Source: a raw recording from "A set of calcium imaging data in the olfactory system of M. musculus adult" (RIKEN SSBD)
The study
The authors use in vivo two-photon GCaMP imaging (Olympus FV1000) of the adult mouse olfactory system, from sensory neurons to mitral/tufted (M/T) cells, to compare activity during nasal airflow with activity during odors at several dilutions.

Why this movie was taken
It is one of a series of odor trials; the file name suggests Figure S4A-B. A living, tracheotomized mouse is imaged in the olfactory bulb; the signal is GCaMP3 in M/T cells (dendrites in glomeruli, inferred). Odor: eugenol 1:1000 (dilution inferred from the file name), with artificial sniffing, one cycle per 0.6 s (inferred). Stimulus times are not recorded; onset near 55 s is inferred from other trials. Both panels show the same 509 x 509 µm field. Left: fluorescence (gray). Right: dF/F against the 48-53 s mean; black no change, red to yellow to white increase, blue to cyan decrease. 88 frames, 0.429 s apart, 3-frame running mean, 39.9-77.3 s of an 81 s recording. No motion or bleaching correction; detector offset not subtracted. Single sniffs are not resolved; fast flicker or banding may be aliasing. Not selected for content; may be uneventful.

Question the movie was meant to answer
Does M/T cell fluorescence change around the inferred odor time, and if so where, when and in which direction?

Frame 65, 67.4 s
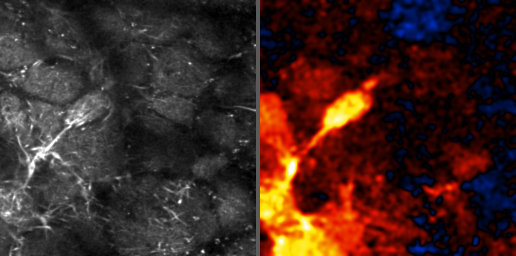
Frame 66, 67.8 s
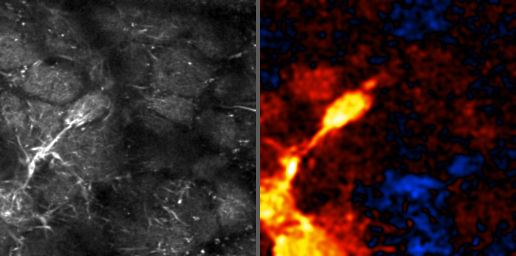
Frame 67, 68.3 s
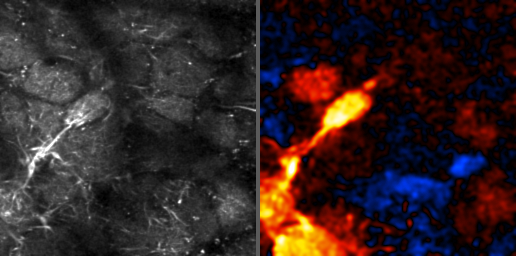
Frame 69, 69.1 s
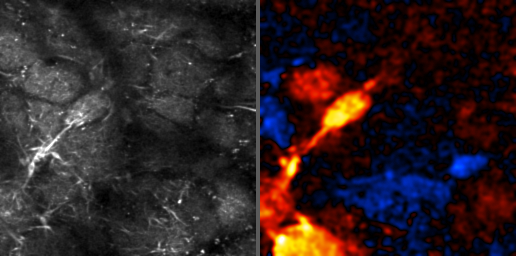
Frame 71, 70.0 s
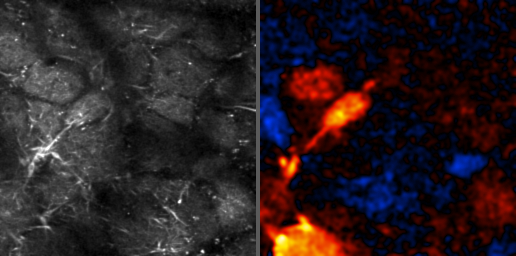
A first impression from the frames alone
An almost pure OFF glomerulus: near silent during the odor, active for several seconds after it. Frames: during the broad excitation this glomerulus is a gap among active neighbours, at most about 10% above baseline late in the response (earlier notes). At 67.4 s, as several other responders fall, it rises across its whole outline to about 27% (notes), holds for seconds and is nearly gone by 75.2 s. The notes report the same reversal in two repeat trials. Knowledge: M/T cells receive both sensory drive and interneuron inhibition. Inference: odor may evoke excitation and inhibition that nearly cancel, with excitation outlasting inhibition at offset; rebound firing or an airflow step at valve switching are alternatives. A rise lasting several seconds is long for simple rebound, which makes residual sensory drive unmasked at offset worth testing.

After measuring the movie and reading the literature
One smell unit brightens when the odor stops
In a mouse smelling eugenol, one oval unit of the olfactory bulb responds only weakly while the odor is on, then brightens to nearly three times that late level when neighbouring units switch off and fades over several seconds, in all three trials of the same field.

Mitral and tufted cells send their output after combining sensory drive with inhibition from local interneurons. The tests that would identify a cause here (air blank, odor duration and dose series, sensory terminals, GABA block) were not available, so what follows is a firm observation on one glomerulus and a tentative explanation.

One large oval glomerulus gives its main response when eugenol ends, in 3 of 3 trials. It is the only one of 11 regions I drew that combines a weak odor response with a larger rise above baseline afterwards. The step at offset is 21-22 points, against a baseline variation of about 1.5 points, and every pixel inside the outline takes part. It stops at the glomerular border, repeats in pattern between trials and survives subtraction of nearby haze. In-plane movement is at most 0.1 pixel. Averaging over three frames cannot create a rise that lasts seconds. The trials share one field, so they show reliability, not generality.

The first description needs corrections. The early rise during odor is haze; after subtraction the glomerulus is at or slightly below baseline. Later in the odor it climbs to 7-11%, so it is not a pure OFF unit. The 27% level is reached at 68.2 s, not 67.4 s, and the signal peaks and decays, above half peak for about three seconds.

Release from inhibition with some excitation remaining is the leading explanation. The oval rises within one frame of the collapse of strongly active neighbours and creeps up late in the odor. Its decay takes seconds, like two other glomeruli that stay active, while the edge glomerulus shuts off within a second. A shared brake should also lift other active glomeruli: the adjacent band rises in 2 of 3 trials, and the bottom-left one in 0 of 3. Rebound remains a serious rival. A suppressed glomerulus shows an even larger raw step at offset, and a small early dip in the oval cannot be excluded; however, the oval is already above baseline just before offset and ends higher. An air step and receptor-level antagonism are also untested.

The record does not mention this and the source paper could not be found. The nearest paper I opened, PMC13066794, already describes mouse M/T glomeruli with separate, persistent OFF patterns and suggests release of inhibition. PMC11908152 describes non-monotonic dose responses that could underlie the effect. What remains new is a single clear example under imposed sniffing. That falling odor itself drives the response is possible but untested.

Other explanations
1. Post-inhibitory rebound, with or without synaptic help, about 22%. For: the suppressed glomerulus near (232,203) goes from -20 to -26% in odor to +13 to +19% at 68.1-68.8 s, a raw step of +35 to +36 points, larger than the oval's +19 to +22. After haze subtraction the oval is -4.5 to +0.5% early in odor, so a true small dip is possible. Against: by late odor the oval is +7 to +11% after subtraction, so it is not suppressed just before offset, yet ends higher above baseline (+34% against +10 to +15%).
2. Airflow or pressure step at valve switching, about 10%. For: no air blank; the study concerns airflow responses. Against: no comparable seconds-long response at onset, which also involves switching (8% at 56.2 s). An asymmetric step, or an onset transient masked by inhibition or shortened by the 3-frame mean, is not excluded.
3. Receptor-level effects (antagonism, inhibition or depolarisation block relieved as odor falls), about 13%. Would give the same trace; sensory terminals were not imaged, so untested.
4. Motion, axial shift or haze, about 3%. In-plane motion at most 0.1 px. Texture inside the oval correlates with baseline at 0.89-0.90 during OFF, lower than late odor (0.94-0.95) but equal to early odor (0.89); a quiet region stays at 0.98. The step has a sharp outline, opposite sign to its surround, and survives haze subtraction. One plane cannot fully exclude axial motion.

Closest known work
Nearest: PMC13066794 (opened; iScience 2026): two-photon imaging of M/T dendrites in mouse glomeruli, Thy1-GCaMP6f, 5 s odors with an odor labelled 'eug' in the panel. Reports M/T subpopulations responding uniquely at onset and offset, anticorrelated ON and OFF patterns, OFF responses persisting after the odor, rebound excitation after suppression, and suggests release of odor-evoked inhibition. Same: signal source, glomerular OFF activation, proposed mechanism. Differs: population analysis, GCaMP6f, no artificial sniffing seen in the passages read. Left as new here: only one glomerulus's trace, with a late ramp then a larger OFF peak under imposed sniffing.
PMC11908152 (opened; preprint): M/T glomeruli in awake mice; nearly half respond non-monotonically to concentration, modelled with interglomerular inhibition and high-affinity input. Supports the idea that falling odor could raise output; no offset result in the passages returned.
PMC4219419 (opened): mitral cells occasionally show off responses, none detected in almost 1000 external-tufted-cell/odor pairs. Cell bodies.
PMC3578271 (opened): juxtaglomerular cells with OFF responses whose latency follows odor duration. Different cells, but the duration test missing here.
PMC8127944 (opened): M/T glomeruli in plumes; the tracking analysis excludes onset and offset periods.
PMC5890244 (opened): M72 sister M/T cells; first sniff only, no odor-offset result in the passages returned.
PMC7335155 (abstract only): antagonism in sensory neurons; bears on rival 3.

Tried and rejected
Drift, duplicated frames and saturation: none of relevance. Chance: the step is about 14 times the null SD. Spill from the bright band or edge glomerulus: rejected for OFF by outline and haze subtraction, but accepted as the cause of the early ON rise. My first argument that the oval never falls below baseline is withdrawn: after subtraction it is -4.5 to +0.5% early in odor. My first claim of a band bump in all three traces is narrowed to 2 of 3 as a rise. Decay correlation of oval with band (0.98) and bottom-left (0.99) rejected as proof of residual odor: the overshoot of the suppressed glomerulus gives 0.94 too. Another glomerulus near (172,106) also rises briefly at offset (+6, +14, +22 points against a pre-odor SD of 4), too variable to count.
Processing: the 3-frame running mean can smear onset and offset by about a frame and dilute a very short onset transient, but cannot create a seconds-long rise. The gamma and unknown black level affect absolute percentages; the separately rendered dF/F panel shows the same step with smaller values (about 11% to about 27%). The excerpt (39.9-77.3 s) covers one odor pulse only. A check failed on a print error and was rerun as a check.

